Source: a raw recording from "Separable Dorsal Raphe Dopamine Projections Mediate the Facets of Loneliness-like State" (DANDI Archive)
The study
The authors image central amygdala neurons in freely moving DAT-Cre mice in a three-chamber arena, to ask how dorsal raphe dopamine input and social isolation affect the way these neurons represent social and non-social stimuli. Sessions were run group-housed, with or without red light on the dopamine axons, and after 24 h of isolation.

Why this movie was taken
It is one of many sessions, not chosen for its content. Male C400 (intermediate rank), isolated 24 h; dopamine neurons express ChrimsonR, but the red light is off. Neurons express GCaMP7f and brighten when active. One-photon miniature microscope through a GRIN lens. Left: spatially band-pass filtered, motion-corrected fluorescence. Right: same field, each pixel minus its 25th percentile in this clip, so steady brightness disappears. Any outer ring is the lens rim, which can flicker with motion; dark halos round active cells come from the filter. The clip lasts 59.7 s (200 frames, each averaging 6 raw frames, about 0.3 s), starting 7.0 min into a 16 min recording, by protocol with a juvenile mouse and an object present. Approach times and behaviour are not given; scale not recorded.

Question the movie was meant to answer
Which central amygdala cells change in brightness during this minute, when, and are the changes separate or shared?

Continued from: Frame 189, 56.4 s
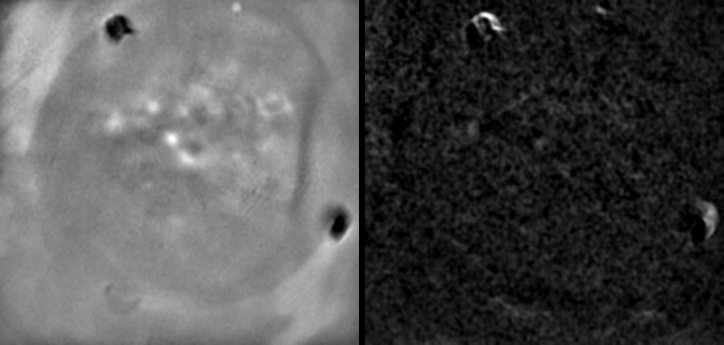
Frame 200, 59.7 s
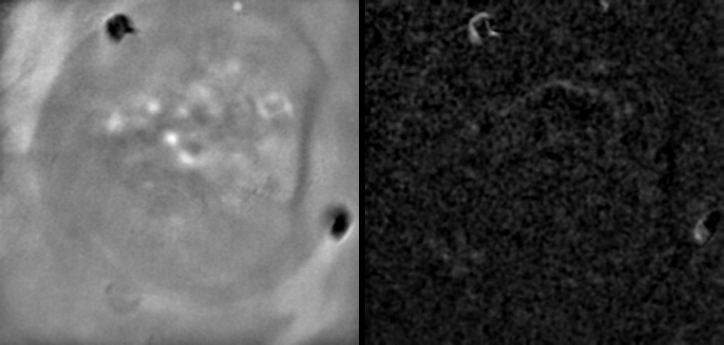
The cluster ends the clip still quiet, with no main cell starting a burst and the left-hand neuron silent for about 18 s. Haze near that neuron is faintly clearer at 58.2 to 58.5 s, so slight local activity is possible. A weak streak beside the opposite-edge group at 57.0 to 58.5 s lies against a dark edge and never grows, which suits local tissue movement or shifting vascular contrast better than firing. The thin arch above the cluster, clearest at 59.7 s, could be a vessel, but unlike the angled lines it does not follow a clear dark path, so a shifting tissue boundary is as likely.

Across the minute, the left-hand neuron burst repeatedly, while two neighbouring cells at the opposite edge, the upper central cell and its lower partner each had one main response. Their timing was mostly separate; the overlap near 17.7 s had staggered onsets. Soft sources beside the left-hand neuron joined some of its bursts, the best sign of local sharing. This suggests partly independent inputs or inhibition, but without approach times none of it can be tied to the juvenile, object or dopamine.

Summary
Central amygdala neurons, mostly GABAergic, inhibit one another and shape defensive, appetitive and social output. GCaMP7f reports their recent firing as calcium that outlasts the spikes.

Here activity was sparse and faded. The left-hand neuron was high at 0.0 s and burst again from about 2.7, 7.8, 13.5, 17.1, 29.1 and 38.4 s, each burst rising over 0.3–0.9 s and usually taking about 2 s to halve. Two neighbouring cells at the opposite edge were active once each: one at 0.0 s, fading over about 10 s, the other from 16.5 s. The lower central cell rose from 0.3 s, peaked at 1.5 s at a little under half the left-hand neuron's strongest signal, and declined over about 15 s. The upper central cell had one strong burst, peaking near 19.8 s.

After about 42 s only faint, local signals changed, and no main cell burst through 59.7 s. Steady brightness persisted, so gross focus loss is unlikely. Reduced excitation or stronger inhibition could explain the quiet.

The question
Partly answered. The left-hand neuron changed most often; the lower central cell changed mainly in the first 15 s, the two opposite-edge cells from 0.0 s and 16.5 s, and the upper central cell from 19.5 s. Changes among these main cells were mostly separate: at 17.7 s two edge cells were high, but with staggered onsets, and at 19.8 s the upper central cell was rising while the edge signals declined. Frame-to-frame changes in these five cells were essentially uncorrelated. The exceptions are soft sources beside the left-hand neuron: one rose with it at 7.8–8.4 s and 13.5 s, and another just before it at 38.1 s. The late quiet was shared. Movement explains little, because the cells stayed aligned while the lens rim shifted, except briefly near 6.3 and 32.4 s. A common slow influence and tonic firing hidden by baseline subtraction remain possible. Nothing can be assigned to the juvenile, object, isolation or dopamine.

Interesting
1. The left-hand neuron started bursts 4–6 s apart early, then 12 and 9 s apart, then fell silent for the last 18 s. This could reflect recurring input, intrinsic excitability or adapting drive. I am confident of the pattern, but not of its cause. Align the full session with behaviour, compare other sessions, and record spikes during synaptic blockade in slices.

2. Neighbouring cells at the opposite edge were active at different times (0.0 versus 16.5 s), with unrelated courses. Neighbours may therefore carry different inputs. Separate sources are likely, since the two signals lie about a spot width apart and the cells shifted far less than that. Two-photon imaging with source extraction could confirm this; cell-type labels could test whether they differ in identity.

3. Thin angled lines flashed repeatedly along the same paths (2.1, 16.8, 19.8, 39.3, 44.1 and 54.9 s). The paths are dark at rest and the flashes are brief, so they are probably vessels changing blood content or focus, perhaps with movement, local activity or arousal. Confidence is moderate for these and low for the arch at 59.7 s, which follows no clear dark path. A plasma dye and a calcium-independent reference channel would separate vessels, neurites and motion.

